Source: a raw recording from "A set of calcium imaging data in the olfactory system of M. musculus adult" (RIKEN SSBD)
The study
A collection of in vivo two-photon GCaMP recordings (Olympus FV1000) from the adult mouse olfactory system, from sensory neurons to mitral/tufted cells, made to compare activity during nasal airflow (natural breathing, artificial sniffing or continuous flow) and during odors at several dilutions.

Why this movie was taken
It is one trial of a guaiacol/acetophenone series under periodic or continuous airflow. Here, inferred from file labels, the odor is guaiacol 1:1000 with continuous airflow instead of sniff pulses; the odor itself may be pulsed. The tissue is olfactory bulb, mitral/tufted cells (dendrites in glomeruli, inferred); GCaMP variant not recorded. Both panels show the same 509 x 24 µm strip, 0.66 µm per pixel. Top: fluorescence (gray). Bottom: dF/F against the mean of 47-52 s; black no change, red +30%, yellow +80%, white +150% or more, blue -25%, cyan -50%. It has a 4 µm blur and no detector offset subtraction. Frames are 0.106 s apart, each the mean of 3 scans, covering 47.0-68.8 s of a 76 s recording. No motion or bleaching correction. Stimulus times are not recorded; onset near 54 s is inferred from sampled trials of the series.

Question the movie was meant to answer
Does fluorescence in this strip change around the inferred odor time under continuous airflow, and if so where, when and in which direction?

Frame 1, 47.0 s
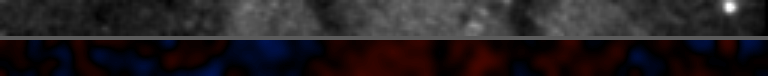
Mitral and tufted cells, the output neurons of the olfactory bulb, probably supply most of this signal through their dendritic tufts. Each principal tuft normally enters one glomerulus, where axons of sensory neurons sharing one odorant receptor release glutamate onto it. Depolarization then lets calcium into the dendrites and GCaMP brightens. Periglomerular and short-axon cells inhibit within and between glomeruli, so an odor can excite some tufts and suppress others. Sensory neurons can also respond to airflow itself, and sniffing normally packages their input into bursts. Continuous flow removes that pulsing, so the trial can test what guaiacol drives without imposed sniff rhythm.

The strip crosses three brighter neuropil territories, roughly 55 to 110 µm wide and separated by dark gaps. These fit glomeruli, with the gaps probably vessels or cell-poor borders, but a strip 24 µm tall cannot show whole outlines. A compact bright spot lies apart from them, perhaps a soma or debris; brightness alone does not mean activity.

The tissue is at pre-odor baseline, well before the inferred onset. The largest territory sits slightly above its 47-52 s mean and one neighbour slightly below, both weakly. That could be ongoing activity, slight motion or noise, and one frame cannot separate them.

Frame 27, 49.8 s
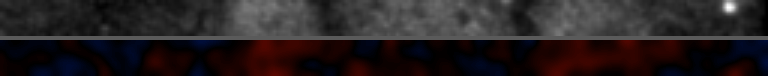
The glomerular neuropil is still at pre-odor baseline, but that baseline is not quiet. The weak offsets seen at 47.0 s did not last: the largest territory lost its slight elevation by 47.4 s, and the territory that had been slightly low is now slightly high. The third territory brightened weakly at 49.3 s, settled within a frame or two and is weakly raised again now. Such brief, few-percent changes may reflect spontaneous or airflow-driven calcium entry into its tufts, but they are close to noise.

The largest swing came in the dim tissue beyond the third territory, around the compact spot. It sank from about 47.4 s to roughly 15% low at 48.0 s, overshot by nearly 10% at 48.8 s and was near its mean by 49.3 s. The compact spot kept its position throughout and the third territory did not follow, so sideways movement is unlikely. Lower ongoing sensory drive or local inhibition could reduce this tissue's calcium for most of a second, though a small change in depth remains possible. An odor response will have to outlast and exceed such fluctuations.

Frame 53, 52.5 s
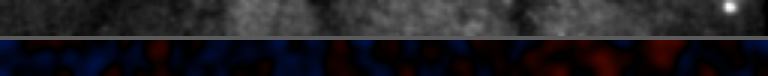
The mitral/tufted neuropil is still in its spontaneous, pre-odor state, and its most active part is the dim tissue around the compact spot. That tissue rose by about 13% at 50.0 s, fell together by nearly 10% at 50.7-50.8 s, partly recovered at 51.1 s, rose by about 10% at 51.6 s and had settled by 52.5 s. The falls and rises stop near the same border with the third territory, so this is probably a separate, dim glomerulus whose tufts share input and fluctuate together, perhaps from ongoing sensory drive with local inhibition. The swings are irregular, so nothing yet suggests a breathing- or sniff-like rhythm.

The compact spot stayed in place and changed about half as much as its surroundings, as a bright, mostly steady structure would. That argues against sideways movement, though shifts in depth remain possible.

The two territories raised at 49.8 s had lost that elevation by 50.2 s, and the first dipped briefly at 52.1 s. None of this sustains, so it sets the background for judging guaiacol.

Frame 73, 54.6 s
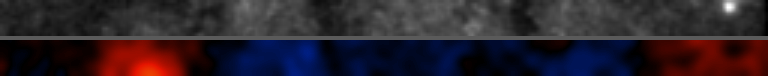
Guaiacol has probably begun to drive one glomerulus: mitral/tufted dendrites in the dim tissue beyond the first territory, on the side away from the compact spot, let calcium in abruptly. They were near baseline at 54.3 s, but by 54.6 s a patch about 60 µm wide is up, by roughly 40% at its core. That size fits one glomerulus, whose tufts share receptor-matched input, and the rise is strongest at the strip's edge, so part of it probably lies outside. Its speed and the inferred onset near 54 s suggest odor-driven glutamate release, though persistence is still untested.

The first territory dimmed weakly by 54.3 s, before this rise was visible, so inhibition from the newly active tufts is unlikely to have started it; inhibition driven by glomeruli outside the strip or baseline drift could have. The third territory rose weakly from 53.6 s, then fell slightly below its mean. The tissue around the compact spot keeps swinging down and up, so its present rise cannot be credited to guaiacol.

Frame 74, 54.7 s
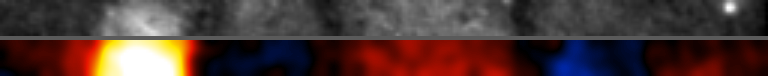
Guaiacol's probable target glomerulus is now strongly excited. Calcium in its mitral/tufted dendrites surged within about 0.1 s, taking the patch from roughly 40% above baseline at its core to 150% or more across much of its width. Once dim, it is now the brightest neuropil in the strip, so a low baseline is not simply inflating the ratio. The compact spot and neighbouring borders hold their places, which argues against movement.

The steep edge beside the first territory fits a glomerular boundary. Sister tufts share sensory input, and in other bulb recordings external tufted cells and gap junctions amplify and synchronize it. Such recruitment probably contributes here, though GCaMP's cooperative calcium binding also steepens the rise.

The largest territory has started to respond too: it steps up by about 15% across its whole width, well beyond its pre-odor fluctuations of about 5%, one frame after the first responder began. The first territory remains marginally low and the third is up to about 10% low in places, so inhibition is possible but unproven.

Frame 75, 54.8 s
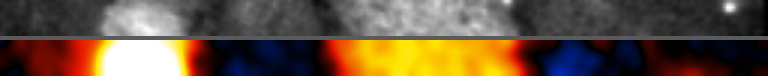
Guaiacol has probably recruited a second site: mitral/tufted dendrites of the largest territory now take in calcium together, rising from about 15% to roughly 70% above baseline in one frame. At about 120 µm wide, this territory is large for one glomerulus (median effective diameter 78 µm; PMC12686850), yet its two halves rise equally and in step, as tufts sharing one receptor's input would. Two adjoining glomeruli with matched drive remain possible.

It lags the first responder by roughly 0.1 s. Its receptors may be less sensitive to guaiacol, so its sensory axons reach effective drive later, or local inhibition may delay its tufts. The first territory, lying between the two, stays weakly low, so excitation is not simply spreading through neighbouring tissue; separate receptor-specific inputs fit better.

The first responder is still brightening, though its ratio is now at the display limit. The third territory remains low in part beside the new response, but this dip began with the first responder's rise, before the largest territory surged, so the largest cannot have started it.

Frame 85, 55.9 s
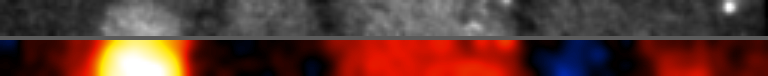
Guaiacol is probably reaching the nose in pulses, because both responding glomeruli now burst together about every 0.6 s. The first responder peaked near 54.9 and 55.5 s, with lows at 55.25 and 55.8 s. The largest territory followed each time by less than 0.1 s, reaching 100-110% above baseline and falling to about 30% between. At 55.9 s the first responder is already refilling, while the largest sits at its low of about 25%. Neither showed this rhythm before odor. In companion recordings of this tissue under periodic airflow, the largest territory swings by 20-30% every 0.6 s even before odor, so a steady airflow carrying pulsed odor fits better than breathing or airflow itself. In other bulb recordings, mitral/tufted cells follow odor pulses much faster than this (PMC9145232).

The first territory, between them, strengthens the case for lateral inhibition. It dropped by roughly 20% at 55.1 and 55.7 s, each time about 0.1 s after the largest territory's peak, and was back near baseline at 55.4 and 55.9 s. Periglomerular or short-axon cells recruited by active neighbours could lower its ongoing calcium entry, although pulsed loss of its own sensory drive could mimic this. Opposite changes across steady borders argue against simple movement.

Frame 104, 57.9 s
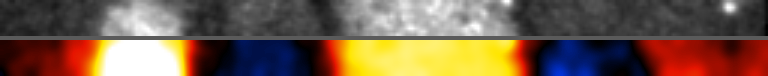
Guaiacol's drive on both responding glomeruli has now lasted about 3 s, far outlasting the pre-odor fluctuations, and it still arrives in bursts 0.6 s apart. Mitral/tufted calcium in the largest territory reached roughly 100% above baseline at 56.2, 56.7, 57.35 and 57.9 s, with falls to about 30% between, so the tufts never emptied fully. The first responder peaked just before each of these and fell only to about 90%. Regular bursts shared by two separate glomeruli fit a common pulsed input better than independent network rhythms.

The first territory dipped with every burst, by roughly 20% at 56.3, 56.9 and 57.5 s, and returned to baseline or slightly above at 56.5, 57.15 and 57.7 s. Its suppression is therefore locked to the bursts, about 0.1 s behind the largest territory's peaks, as inhibition driven by the neighbours would be.

Part of the third territory stays mostly about 10% low, deepest as each burst builds and briefly near baseline as it fades, so a slow suppression seems to carry a weaker pulsed one. Tissue around the compact spot has risen to 10-20%, touching 30% at 57.05 s, above its pre-odor swings, perhaps a weak response that builds slowly.

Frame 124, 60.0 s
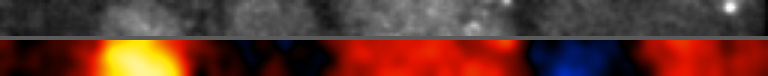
Guaiacol's two responding glomeruli are still being driven in bursts, and the first territory is released from suppression between them. Mitral/tufted calcium in the largest territory peaked at 58.5, 59.15 and 59.75 s and emptied to about 25-35% above baseline at 58.2, 58.85, 59.45 and now 60.0 s, keeping the 0.6 s rhythm. Its peaks slip from about 95% to 85-90%, a mild decline that adaptation of its sensory input or growing inhibition could cause. The first responder weakened at the same troughs but held 85-100%, so stronger input or calcium that had not yet cleared keeps its tufts loaded. The low at 60.0 s fits the rhythm, so it looks like another trough, not the odor's end.

The first territory fell about 15-20% at 58.1, 58.65, 59.25 and 59.85 s and was at or slightly above baseline at 58.3, 58.9, 59.5 and 60.0 s. Inhibition locked to neighbouring bursts fits this well; antiphase input could still mimic it.

Part of the third territory stays about 10% low through most of each cycle, nearing baseline only briefly around 58.8 and 59.35 s, so slower inhibition probably adds to a burst-locked part. Tissue around the compact spot stayed mostly 15-25% high, dipping to about 10% at 59.4 s and jumping to 35% at 59.6 s.

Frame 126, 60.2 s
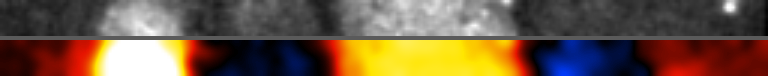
Guaiacol's drive has resumed, so 60.0 s was indeed a trough between bursts. Mitral/tufted dendrites of the first responder refill first, going from under 100% to the 150% display limit across most of their glomerulus by 60.1 s. The largest territory reaches only about 50% then, and 80% by 60.2 s. Judged by half-rise, it follows by about 0.06 s, less than the 0.1 s at onset but in the same order as on every burst so far. The delay probably belongs to the glomeruli themselves: a less sensitive receptor or stronger local inhibition would make the second set of tufts start later, and calcium left from earlier bursts may shorten the lag.

The first territory was about 5% up at 60.1 s, when the first responder was already strong, and turned marginally low only as the largest territory surged. Inhibition recruited mainly by the largest territory, or arriving with a delay from either neighbour, would fit; antiphase input is still possible.

The low part of the third territory deepened to about 15% below baseline, as it has when earlier bursts built up. Tissue around the compact spot lost roughly a third of its elevation, which is still within its usual swings.

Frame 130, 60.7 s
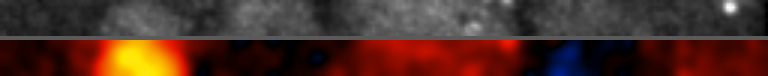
Sensory drive to both guaiacol-responsive glomeruli has dropped after the latest burst, and their mitral/tufted dendrites are clearing calcium. The first responder peaks at about 60.3 s, with the largest territory reaching nearly 90% a fraction of a frame later. The largest then falls to about 45% at 60.5 s and 17% at 60.7 s, below every trough since the bursts began. The first responder is down to about 60%, also lower than its recent troughs of 85-100%. The 0.6 s rhythm would have both glomeruli refilling by now, and neither is, so the next odor pulse is late, weak or absent.

The first territory sinks to about 15% below baseline at 60.4 s, some 0.1 s after the largest territory's peak, and returns to baseline as the largest empties. That timing favours inhibition tied to the neighbours, though antiphase input could match it. The low part of the third territory shrinks to about 5% but persists, so part of its suppression follows the bursts and part seems slower.

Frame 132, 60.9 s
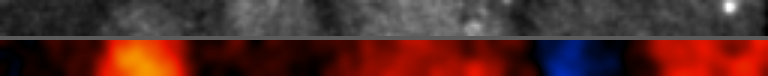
Guaiacol's drive is probably ending: the first responder's mitral/tufted dendrites keep clearing calcium, falling from about 60% to 40% above baseline, their lowest since the response took hold. After the 60.0 s trough these tufts refilled within about 0.1 s; now they have not, although the burst expected near 60.7 s is overdue. The largest territory dips to about 10% at 60.8 s and regains only 17%, without the first responder's usual lead, so this is not yet a new burst. A late burst could still reverse it.

The first territory turns weakly positive as the largest empties, again fitting release from inhibition. The third territory's low part instead widens and deepens slightly, so its suppression is poorly explained by the largest territory's current activity; slower inhibition, sources outside the strip or drift remain possible.

Tissue around the compact spot jumps from about 10% to 25% by 60.9 s, about twice its largest pre-odor swing, while both responders are low. It is probably on separate input.

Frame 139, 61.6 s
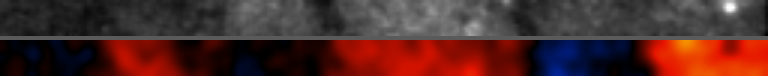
Guaiacol's drive has now largely ended, probably through odor removal. The first responder's mitral/tufted dendrites managed only a small rebound, from about 40% to nearly 50% above baseline at 61.0 s, then cleared to roughly 20% by 61.5 s and 16% by 61.6 s. The largest territory rose weakly with it, from about 17% to 27%, and is still near 20%. This rise peaked 0.7-0.8 s after the last full burst, later than the 0.6 s rhythm predicts, and no second one follows. It also appears in a repeat of the trial, so residual odor, or rebound after inhibition lifts, is likelier than noise or continued pulsing.

The first territory hovers at or slightly above baseline without its former deep dips, as expected if neighbouring bursts were inhibiting it. The third territory's low part stays about 5-10% down, so slow inhibition or drift outlasts the burst-locked suppression.

Tissue around the compact spot falls to about 20% at 61.4 s, then climbs to nearly 40% by 61.6 s. That far exceeds its pre-odor swings and opposes the first responder's decline, so separate input or release from inhibition is likely.

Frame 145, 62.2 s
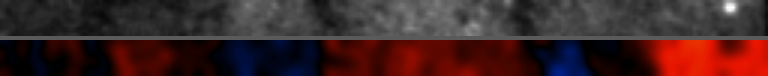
Guaiacol's bursts have not resumed, so the two responders are in the slow tail of the response. Mitral/tufted calcium in the first responder eases from about 16% to 8% above baseline; the largest territory wavers near 20%, then slips to about 11%. A drop this gradual, with no 0.6 s pulsing, fits residual calcium clearance, perhaps with weak lingering input.

The first territory goes weakly positive at 61.9 s, while the largest is slightly raised, then falls marginally below baseline by 62.2 s as the largest declines. A change this small, without a strong neighbouring burst, resembles its ongoing pre-odor fluctuations and says little about inhibition.

Tissue around the compact spot holds 35-40% until 61.8 s, drops to about 20% by 62.0 s and regains nearly 30%. It stays high while both responders drain, so it is not simply sharing their fast, pulsed drive; slower odor-related input to a separate glomerulus, or release from inhibition, could hold it up. The dips on this plateau are about as large as its irregular swings before odor. The third territory's low part persists weakly, at about 5%.

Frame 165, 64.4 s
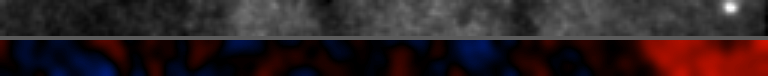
Both guaiacol responders have now emptied, and the slower one finishes last. Mitral/tufted calcium in the first responder falls from under 10% above baseline to within noise by about 62.6-63.0 s, while the largest territory holds roughly 10-15% until 63.3 s and is patchy around zero by 64.4 s. Weak residual input or slower clearance probably explains that longer tail. No burst returns, which supports the end of effective odor drive.

The first territory stays within about 10% of baseline, without its odor-time dips, as expected if strong neighbouring bursts had caused them. The third territory's low part shrinks unevenly and is nearly gone by 64.4 s, so slow, reversible inhibition now fits better than one-way drift such as bleaching.

Tissue around the compact spot instead holds mostly 25-40% until 64.0 s, easing to about 20% at 64.4 s. Such a plateau, unlike its pre-odor swings, suggests a prolonged, weak odor-related response. A repeat of the trial shows a similar slow rise and fall, which makes a chance focus shift less likely.

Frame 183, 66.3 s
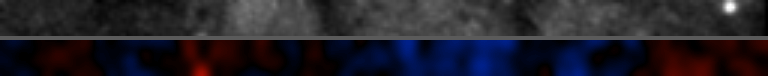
Guaiacol's second responder has probably moved from clearance into mild suppression. Mitral/tufted calcium in the largest territory slips below baseline from about 65.1 s, and by 66.3 s it is roughly 5-10% low, most in the half beside the third territory. This undershoot comes well after the last burst, so slow inhibition, afterhyperpolarization or reduced sensory input after odor would fit. The same slow undershoot follows guaiacol in a repeat trial, but not in an acetophenone trial where this territory also responded, so bleaching is unlikely. The first territory dips weakly near 65.0-65.2 s but recovers, and the first responder stays near baseline apart from a narrow raised column by the first territory, too small to call a renewed response.

Tissue around the compact spot has left its 30-40% plateau and now swings between about 25% at 64.8 and 65.9 s and 5-10% at 65.6 and 66.3 s. Its average remains above the pre-odor level, so a prolonged odor-related elevation seems to be fading, with its usual fluctuations on top. The third territory wavers within about 6% of baseline, no more than before odor.

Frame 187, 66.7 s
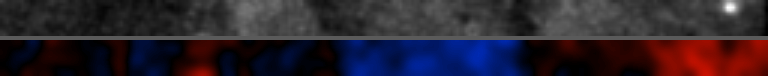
Suppression has spread through the whole of guaiacol's second responder. Calcium in the largest territory's mitral/tufted dendrites was low mainly on the side beside the third territory at 66.3 s. By 66.7 s it is roughly 10% low from border to border, still slightly deeper on that side, so these tufts probably share the cause: slow inhibition, afterhyperpolarization or weaker sensory input after odor. Its stop at both borders, while neighbours hold or rise, argues against bleaching, though a local focus shift remains possible.

Tissue around the compact spot climbs from about 5% to 15-20% above baseline, mostly by 66.5 s. This is one more of its irregular swings, too small and brief to be a new odor response. The third territory returns from about 5% low to marginally positive during this rise, within its own fluctuation.

The first territory dips weakly at 66.5-66.6 s and recovers, within its usual fluctuation. The first responder stays near baseline.

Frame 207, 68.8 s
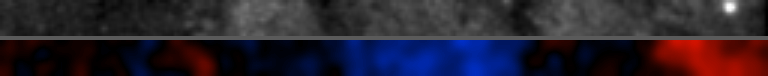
Guaiacol's second responder stays suppressed long after its bursts ended: calcium in the largest territory's mitral/tufted dendrites remains roughly 8-14% low, weakest near 67.7 s and usually deepest beside the third territory. It has now been low for over 3 s without recovering. An afterhyperpolarization triggered by the last burst would have to be unusually slow, so prolonged inhibition or reduced sensory input seems likelier. A repeat trial reaches the same depth at the same time, which makes chance drift less likely, though a slow focus change common to both trials remains possible.

The first territory sinks nearly 10% at 67.0 s, recovers by 67.2 s and is again about 5% low until 68.0 s and at 68.4-68.6 s. These dips are about as small as its pre-odor ones, so its own fluctuations or weak shared inhibition could explain them.

Tissue around the compact spot averages about 15% high but swings widely, from nearly 30% at 67.8 s to about 5% at 68.2 s, so uniform bleaching cannot explain the whole pattern. The elevation is about half its earlier plateau, as a slow response that is fading would be. The first responder's brief, weak rise at its outer edge near 68.1-68.5 s is no renewed burst, and the third territory hovers near baseline.

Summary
Sensory neurons sharing one odorant receptor converge on a glomerulus, where their glutamate lets calcium into mitral/tufted dendrites while local interneurons inhibit. GCaMP probably reports that dendritic calcium here. Before odor (47-54 s), the tissue fluctuated weakly and without a clear rhythm, most strongly around the compact spot. At 54.6-54.7 s one dim glomerulus surged to 150% above baseline or more. The largest territory began to rise at 54.7 s, reached about 70% at 54.8 s and later about 100-110%. Both fired ten bursts 0.6 s apart, together, over about 6 s, most likely because the odor arrived in pulses. The first territory, lying between them, dipped 15-20% after each burst, and part of the third stayed about 10% low with a weaker pulsed component until about 64 s; inhibition is a plausible but untested cause. The last burst peaked at 60.3 s, a small rebound followed at 61 s, and both responders neared baseline by 63-64 s. The largest territory then fell about 10% below baseline from about 65 s to the end. Tissue around the compact spot rose slowly from about 56 s to 30-40% at 61.6-64 s, then fell to about 15%.

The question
Yes: fluorescence changes near the inferred odor time, in both directions and by territory. Increases began at 54.6 s in the first responder and at 54.7 s in the largest territory; the 54.8 and 60.2 s frames show the strong response, and 62.2 s its tail. The first territory decreases with each burst, for example at 55.1 and 55.7 s. Part of the third territory is low from 54.6 s, before the largest territory's surge. The 68.8 s frame shows the late undershoot. A repeat of this trial shows the same ten bursts, opposite dips, slow rise around the compact spot and undershoot, so these changes are reproducible. Attribution to guaiacol still rests on inferred timing, because there is no blank trial or recorded odor pulse.

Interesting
1. The bursts are probably paced by odor pulses, not airflow. No 0.6 s rhythm runs before odor here, and the responders lose it afterward. In periodic-airflow trials of the same tissue, the first and largest territories swing by about 25-30% at 0.6 s even before odor, so these glomeruli also sense airflow itself. I am confident of the bursts and fairly confident of their source. Recording odor concentration at the nose, then changing pulse rate, would settle it.

2. The first responder led the largest territory by about 0.1 s at onset and by about 0.05 s on each later burst, again in the repeat. Receptor sensitivity or local inhibition could set this lag; GCaMP saturation in the stronger responder could exaggerate it. Confidence is good for the order and moderate for the size, which is under one frame. Faster imaging across guaiacol dilutions should shorten a sensitivity-based lag; imaging sensory axons would show whether it begins before the bulb.

3. The first territory dipped about 0.1 s after each peak of the largest territory, and the largest undershot long after its own bursts. Inhibition could sharpen glomerular contrast, then leave a slow aftereffect; a pulsed loss of the first territory's own sensory drive could mimic the dips, and slow focus change the undershoot. The undershoot is absent in an acetophenone trial where the same territory also burst, which argues against bleaching. Confidence is high for the dips and moderate for the undershoot as events, but low for inhibition as their cause. Blanks and a structural reference channel would test drift, while local GABA-receptor block or interneuron silencing would test inhibition.

